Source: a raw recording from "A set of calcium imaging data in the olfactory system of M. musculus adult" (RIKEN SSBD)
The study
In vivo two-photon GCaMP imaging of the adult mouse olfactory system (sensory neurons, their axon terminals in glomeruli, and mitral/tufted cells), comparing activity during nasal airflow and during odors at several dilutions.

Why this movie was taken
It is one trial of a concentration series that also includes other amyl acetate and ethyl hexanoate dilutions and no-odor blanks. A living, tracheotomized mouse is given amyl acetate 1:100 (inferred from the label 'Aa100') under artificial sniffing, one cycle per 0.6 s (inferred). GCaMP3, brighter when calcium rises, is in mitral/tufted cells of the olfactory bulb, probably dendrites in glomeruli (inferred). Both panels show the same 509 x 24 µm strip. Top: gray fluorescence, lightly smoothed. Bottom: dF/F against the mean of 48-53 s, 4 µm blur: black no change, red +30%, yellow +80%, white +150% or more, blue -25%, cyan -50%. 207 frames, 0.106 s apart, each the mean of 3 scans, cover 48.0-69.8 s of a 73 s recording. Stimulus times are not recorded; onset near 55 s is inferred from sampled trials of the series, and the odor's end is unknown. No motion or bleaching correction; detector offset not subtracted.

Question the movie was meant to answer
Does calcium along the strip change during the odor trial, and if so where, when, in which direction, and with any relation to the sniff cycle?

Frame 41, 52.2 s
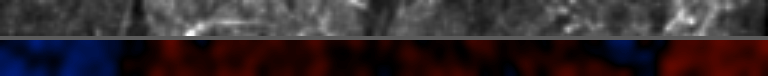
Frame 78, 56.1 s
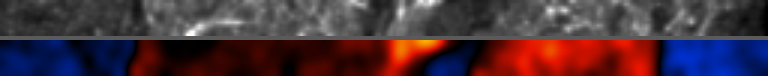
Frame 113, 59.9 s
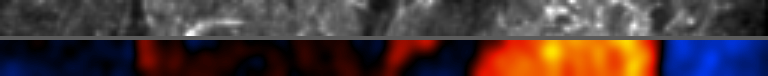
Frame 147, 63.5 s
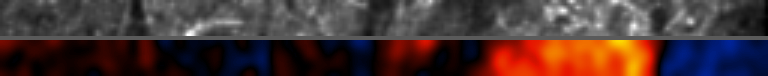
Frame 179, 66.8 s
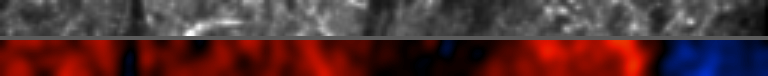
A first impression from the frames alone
Suppression lifts seconds before excitation fades, at different times in the two suppressed territories. Seen: both outer territories fall at odor onset. Neuropil beyond the first gap changes from low to near or above baseline around 60.8 s. The end segment recovers to near baseline at comparable sniff phases by about 62.9-63.6 s. At those times the adjoining recruited unit is still about 30-60% above baseline. Established: suppressed mitral/tufted cells can reflect reduced glutamate input as well as lateral inhibition. Inference: suppression proportional to the recruited unit's activity would fade with it, so the early release favours lost airflow-driven input or inhibition with a threshold. Different release times suggest separate causes or separate odor clearance at different receptors.

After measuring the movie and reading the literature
Dimmed patch partly recovers beside an active neighbour
In one trial with strong amyl acetate, a dimmed patch of a mouse's olfactory bulb partly recovered around the apparent end of the odor while the excited patch next to it faded more slowly, but drift like that in a no-odor trial could account for almost half of the recovery.

Two limits come first. No recorded odor valve, repeat at 1:100, glutamate signal or GABA block was available, so the cause of the suppression is untested. And the blank did not come out clean: its end segment (E) rises by 0.056 over the interval in which E recovers by 0.123 in the amyl acetate 1:100 trial.

What is seen in that trial is as the first reader described, but smaller. E goes from -0.19 to -0.06 with a break at 61.2-61.7 s, the left block (L) from -0.05 to +0.05 with a break at 60.6 s, and the excited unit (U) falls only 21% over the first recovery window. With the blank subtracted, E recovers 44%, then 28% and 47%, while U declines 21%, 38% and 52%. So E leads U clearly only in the first two seconds or so. Motion and saturation are negligible, and the gray panel agrees. Three-scan averaging and the 4-um blur cannot shift events by seconds; baseline choice and slow drift can alter amplitude, as the blank shows.

The other movies suggest what the release means. E breaks at 61.2-61.9 s in 3 of 4 odor trials, near where strongly excited tissue switches off in ethyl hexanoate 1:2700 (61.6 s) and amyl acetate 1:900 (61.2-61.4 s). I infer odor-off near 61.5 s. Ethyl hexanoate 1:2700 suppresses E without exciting U. Across those three trials an odor-on model explains E better than U, linear or thresholded (R2 0.82, 0.53, 0.66), and odor-on plus a slow U term does best (0.95). But ethyl hexanoate 1:300 contradicts a general rule: E climbs above baseline with the odor still on, and a U threshold then fits better than odor-on (0.54 versus 0.31). In the 1:100 trial alone the two models tie (0.907 versus 0.905). The threshold idea is therefore disfavoured, not excluded.

U's persistence is not simply slow indicator decay, since it falls 71% at 1:900 with the same indicator. Its sniff modulation stays at 2.2 times baseline late in the 1:100 trial, which suggests lingering odor; a phase change that outlasts the response at 1:900 weakens that argument.

L's earlier release is robust within its trial but present in 1 of 2 amyl acetate trials, and it precedes inferred odor-off for no known reason. Separate causes remain unproven.

Nearest known is PMC8059884, with glutamate-matched suppression and slow post-odor excitation. The source paper could not be read. What is left is one trial's mismatch between neighbours: ordinary in kind and modest in size.

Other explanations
Inhibition from visible U, linear. For: after blank correction, E recovery and U decline in Aa100 are similar from 64.4 s on (28% and 47% versus 38% and 52%); the best joint fits need a slow U term. Against: Ehx2700 suppresses E without U; Aa100 separates in the first window (44% versus 21%). 10% as sole cause; about 50% as a slow contributor.

Thresholded inhibition from U (first reader). For: fits Aa100 alone as well as odor-on; beats odor-on when Ehx300 is included (0.54 versus 0.31). Against: worse for Aa100 + Aa900 (0.884 versus 0.943) and fails to predict Ehx2700. 10%.

Inhibition from glomeruli outside the strip, ending at odor-off. For: could explain 3 trials and odor-specific Ehx300. Untested. 35%.

Lost or antagonized airflow-driven input to E. For: halved sniff modulation, PMC8059884. Untested, no terminal or glutamate signal. 35%.

Slow drift or flow change. For: blank E has a -0.03 to -0.06 dip and rises 0.056 over the same interval; bootstrap break in blank 61.1 s (60.6-62.8) overlaps. Against: odor rises are 2.2-2.5 times larger, outside the blank range. 10% as the whole effect; likely a sizeable part.

Slow GCaMP3 decay prolongs U. Against: same indicator gives a 71% fall at 1:900 by 62.6-64.4 s. Under 5%.

Separate causes for L and E. For: break 60.6 versus 61.2-61.7 s within one trial, robust to fit window. Against: L is barely suppressed in Aa900, where its break is unstable (61.1-62.2 s, either sign); L's Aa100 break also precedes inferred odor-off, unexplained. 30%.

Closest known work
PMC8059884 (opened; nearest). Same: suppressed mitral/tufted calcium, nearly always with reduced glutamate, and prolonged glutamate increases that return slowly after odor offset. What is left: comparing release of suppression with decay of excitation in adjacent tissue, in one trial.

PMC11908152 (opened). Same: higher excitation with higher suppression in subsets of glomeruli, modelled with interglomerular inhibition. Differs: response amplitude; passages read do not treat post-odor release.

PMC7335155 (opened at keyword passages). Receptor-level antagonism, a candidate cause. Differs: mixtures; no release timing seen.

PMC7378796 (opened at passages). Sniff-locking; cites Iwata 2017. Differs: not about odor suppression.

PMC3578271 (abstract only). Juxtaglomerular cells coding odor offset. Differs: cell type.

PMC6367436 (abstract only). Sparse lateral inhibition from a handful of glomeruli. Compatible, not a test.

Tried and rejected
- Equal recovery fraction at both amyl acetate dilutions: withdrawn, not stable under blank subtraction.
- 'Odor presence sets E's suppression' for all odors: withdrawn, Ehx300 contradicts it.
- Rejecting a U threshold outright: withdrawn for Aa100 alone.
- Sniff phase as proof of lingering input: downgraded to suggestive.
- Blank as a clean null: rejected.
- Slow indicator as the main cause of U's persistence: rejected by deconvolution and the Aa900 comparison.
- Motion, duplicates, saturation: rejected.
- Blur from U creating E's recovery: unlikely. Uncorrected recovery is seen in columns up to about 100 px from U, and U was falling.
- U's own break in Aa100 is not defined (60.1 or 63.0-63.3 s by fit window).
- U-only fit in Ehx2700 has R2 0.96 but a positive gain, so it is not inhibition.
- Not possible here: same-dilution repeats, a recorded odor valve, sensory-terminal or glutamate imaging, GABA block.

